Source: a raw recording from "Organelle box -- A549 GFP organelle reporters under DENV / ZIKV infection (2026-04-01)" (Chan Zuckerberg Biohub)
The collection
Live A549 human lung adenocarcinoma cells, each well carrying one GFP-tagged organelle marker (SEC61B, TOMM20, EEA1 or CLTA), were imaged in 3D every 6 hours on a spinning-disk confocal, uninfected or with Dengue or Zika virus, two replicate wells per condition. For CLTA there are 17 Zika, 18 Dengue and 17 uninfected fields.

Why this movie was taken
It is one Zika-well field (well D6), not chosen for what it shows, and may be uneventful. Left: GFP-CLTA, marking clathrin-coated vesicles, as a maximum projection that may not span the cells' whole depth, at gamma 0.7; the brightest parts can saturate. Right: label-free phase, one plane. Four frames, at 0, 6, 12 and 18 h after the first; filming began a few hours after virus was added, dose not given. 0.352 µm per pixel. No channel reports which cells are infected. Cells can move, divide or detach unseen between frames. Contrast is fixed across movies; bleaching, drift and focus are uncorrected. Fields of one well may overlap and are not independent replicates.

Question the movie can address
Do the distribution and brightness of the CLTA signal, and the cells' shape and number, change or stay the same over 18 h in a Zika-virus well, and how does this compare with uninfected and Dengue wells?

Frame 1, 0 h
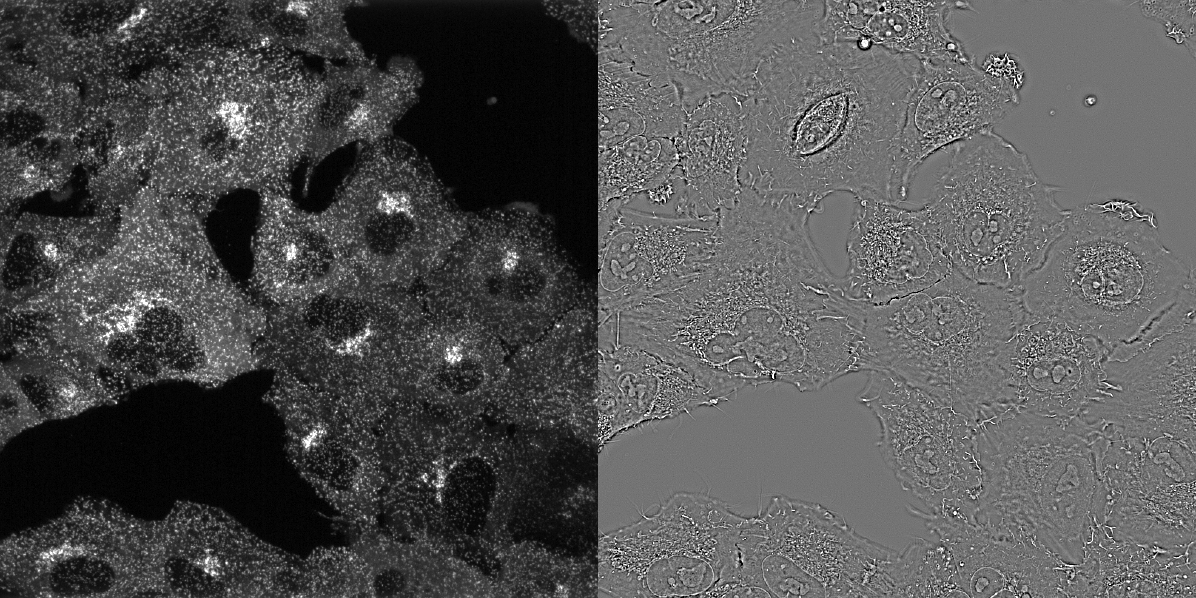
These A549 lung epithelial cells are running steady clathrin traffic. GFP-CLTA, a clathrin light chain, joins heavy chains in triskelia that assemble into coats. At the plasma membrane, coats gather receptors and pinch off vesicles; at the trans-Golgi network (TGN) and endosomes they sort cargo, such as lysosomal enzymes. In other cells a coat lasts roughly a minute, so frames 6 h apart compare steady-state distributions, not individual vesicles.

Both pools appear present. Fine puncta cover each cell, including over nuclei, where the projection probably captures coats on the membrane above or below. Brighter clusters beside most nuclei probably mark TGN and recycling endosomes, compact in some cells and spread along the nucleus in the large cell with a lobed nucleus or several nuclei. The diffuse haze is probably unassembled clathrin and unresolved coats; its level differs between cells, as expression might.

Zika is known to enter largely by clathrin-mediated endocytosis, replicate on ER membranes and exit through the Golgi, so infection could disturb this traffic or kill cells. Now, a few hours after virus addition, most cells are flat, spread and joined in sheets around open gaps, with clear nucleoli. I see no widespread rounding or vacuolation, but nothing identifies infected cells.

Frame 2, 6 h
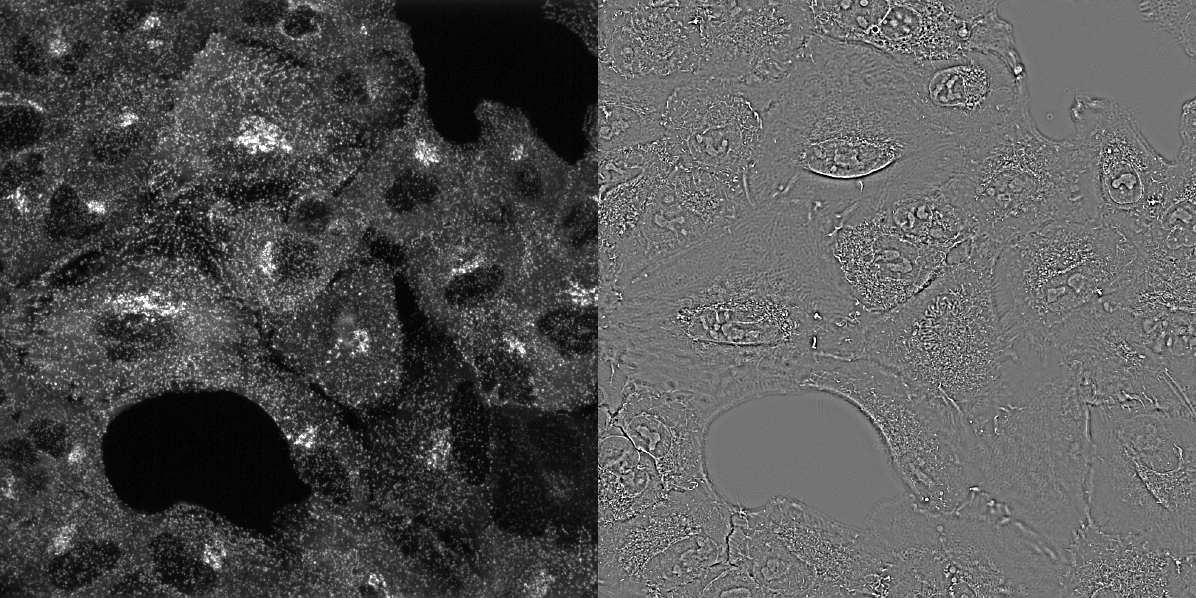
The A549 sheet is still spreading and closing its gaps. Cells now cover the small openings in the centre, cells have moved into part of the upper open area, and the lower gap has shrunk to an enclosed hole with a smooth, concave rim. Elongated cells bend along this rim, which suggests tension, perhaps from a contractile actin cable as in other epithelia. Migration, spreading and unseen divisions could all contribute.

Clathrin traffic keeps its two-pool layout: puncta still cover the cells, and CLTA clusters persist beside most nuclei, so there is no general collapse of the TGN/endosomal pool. In one central cell with dense phase granules, the cluster is more broken up, beside a diffuse CLTA patch; infection, cell thickness or normal variation could explain it. The haze is somewhat dimmer in several cells, which thinning or bleaching could cause without lost clathrin. Nothing shows widespread rounding or detachment, so any infection here has not yet visibly stopped the sheet from expanding.

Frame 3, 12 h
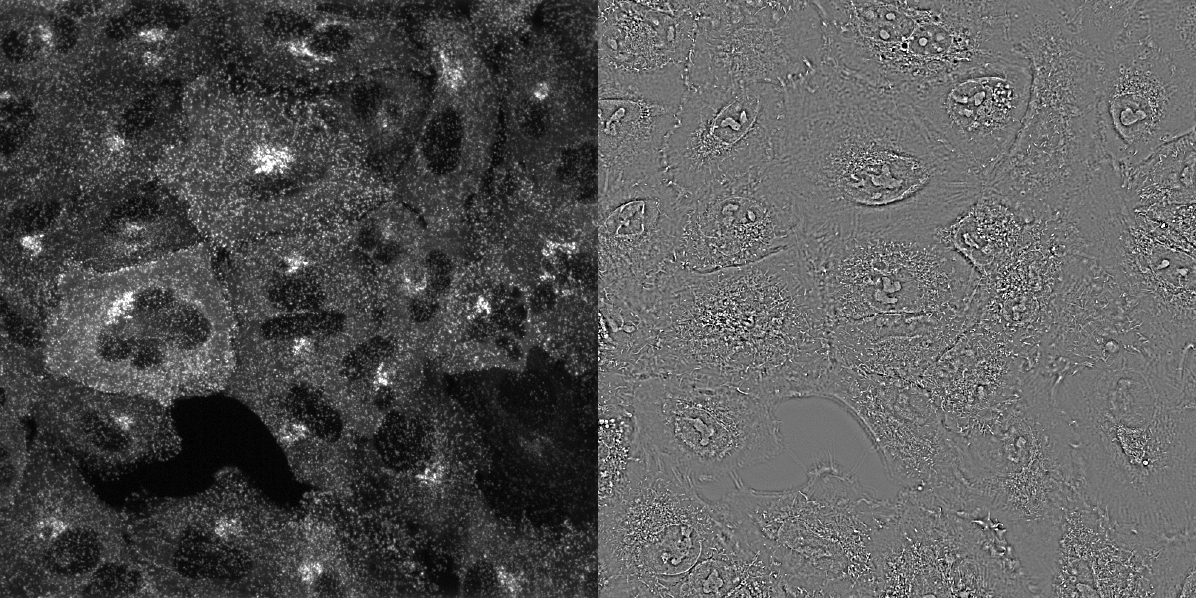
The A549 sheet keeps closing its gaps. Cells now cover the upper open area, where they spread flat and elongated, and the lower hole has halved, from about 2,350 to 1,230 µm². Its left and lower rim has become uneven as cells push in, one with a thin, ruffled edge, while the opposite side keeps its smooth, concave arc. This suggests crawling by actin-driven lamellipodia on the advancing sides, so an actin cable, guessed at 6 h, is probably not the only driver.

Clathrin's two pools persist, and the cluster in the large upper cell, probably TGN and endosomes, is now more compact. Beside the hole, a sharply bordered cell has brighter CLTA haze than its neighbours, around several dark, CLTA-poor regions and dense phase granules. It is probably the large, bright cell with the lobed nucleus seen there at 0 h, now contracted and thicker. Zika can cause ER-derived vacuoles in other cells (PMC6971992), but this phase plane shows neither clear vacuoles nor a nuclear outline there, so it cannot settle what the dark regions are. Two cells right of centre look compact with sharp phase borders, yet most neighbours remain flat and attached.

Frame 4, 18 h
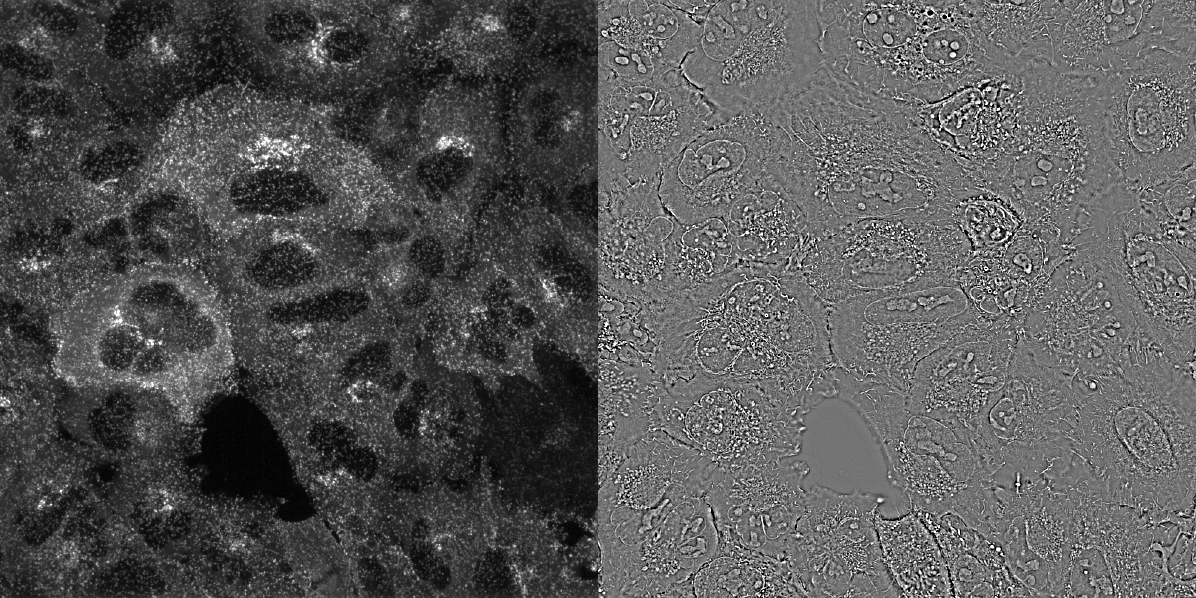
The A549 sheet is still closing its remaining hole, but more slowly: the hole loses about a quarter of its area, from roughly 1,230 to 890 µm². Closure is asymmetric. Cells filled the lower-left arm, leaving a ragged front there, while the opposite, concave edge stays smooth and barely moved. Other epithelia crawl at convex edges and use purse-string contraction at concave ones (PMC12527913), so crawling probably did most of the work.

Clathrin's perinuclear pool now stands out less: the brightest clusters drop by about a fifth relative to their surroundings. In the large upper cell the cluster spreads along the nucleus, and in the bright cell beside the hole it is in pieces. Puncta keep their density and sharpness and overall CLTA signal holds, so focus loss or bleaching alone is unlikely. One of two uninfected fields and a Dengue field dim too, so this need not be Zika. Crowding may lift clusters out of the imaged planes, or the cell cycle may spread them: in other human cells the Golgi is compact in G1 and extends around the nucleus by G2 (PMC7290758).

Phase now outlines nuclear lobes or several nuclei in that bright cell, not vacuoles, around a granular centre. Zika builds a ring-shaped ER compartment in other cells (PMC8699624), but a smaller lobed nucleus around a CLTA cluster also occurs in an uninfected well. The two compact cells right of centre look more contracted, possibly stressed; uninfected wells contain rounded cells too.

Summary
These A549 cells use clathrin in two main places: coats at the plasma membrane take up cargo, while coats at the TGN and endosomes sort it. GFP-CLTA puncta cover the cells in all four frames, with perinuclear clusters that probably mark TGN and endosomes. The sheet grows from about 79% to 98% of the field. Its lower gap became an enclosed hole of about 2,350 µm² at 6 h, then shrank to 1,230 µm² at 12 h and, more slowly, to 890 µm² at 18 h; the upper open area was covered by 12 h. Nuclei rise from roughly 24 to 43 by eye, faster than covered area, so cells become crowded; unseen divisions and immigration probably both contributed. The ruffled front at 12 h favours crawling over purse-string closure alone. By 18 h many clusters look dimmer or looser, but puncta remain. In the large upper cell the cluster is broad at 6 h, compact at 12 h and spread again at 18 h, so its dispersal is not steadily progressive. One cell beside the hole stands out at 12 and 18 h, with brighter CLTA than its neighbours around several nuclear lobes or nuclei; it is probably the bright cell with a lobed nucleus there at 0 h.

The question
This movie shows stable layout with modest change. The two-pool CLTA pattern persists, mean CLTA signal in covered areas falls only about 6% and puncta density about 7%, while the brightest clusters lose about a quarter of their contrast from 0 to 18 h. One uninfected field loses about as much, and another keeps its peak contrast but has a smaller share of signal in clusters; two other Zika fields and one Dengue field also decline. In these few fields I find no Zika-specific CLTA change. Puncta stay sharp, so defocus is unlikely; crowding is a plausible cause. Cells spread and fill gaps in the uninfected, Zika and Dengue fields alike. There is no widespread rounding or death here, with two compact cells at 12 and 18 h, and rounded cells occur in uninfected wells too. In another study, A549 impedance began to fall about 24 h after Zika infection (PMC9431523), so intact shape here does not exclude infection. Infected cells cannot be identified, and a firm comparison needs all fields grouped by well.

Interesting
1. The bright cell beside the hole has several nuclear lobes or nuclei at 12 and 18 h, with CLTA clusters between them at 18 h. It could be polyploid, a product of failed division, or a cell whose nucleus is indented by a swollen central compartment. A lobed nucleus in probably the same cell at 0 h, and a smaller example in an uninfected well, weaken a Zika explanation. I am fairly sure of the shape, not the cause. DNA, lamin, TGN and viral-antigen staining, and the frequency in uninfected wells, would separate these.

2. A cell at the upper edge contains dark, round, droplet-like phase bodies beside its nuclei, already present at 0 h and clearest at 18 h; the bright round bodies inside the nuclei are nucleoli. They could be lipid droplets or vacuoles. Zika increases droplets in neural cells (PMC9992922) but reduces them in other human cells (PMC7381349), so they do not indicate infection. My confidence in their identity is low; a lipid dye with endosome and viral-antigen staining would test it.

3. The hole closes from the left and below, while its opposite, concave rim stays smooth and nearly still from 6 to 18 h. I am confident of the asymmetry; that rim may be under actin tension while the others crawl. Minutes-scale actin and myosin imaging, with Rac or Arp2/3 inhibition, would test this.

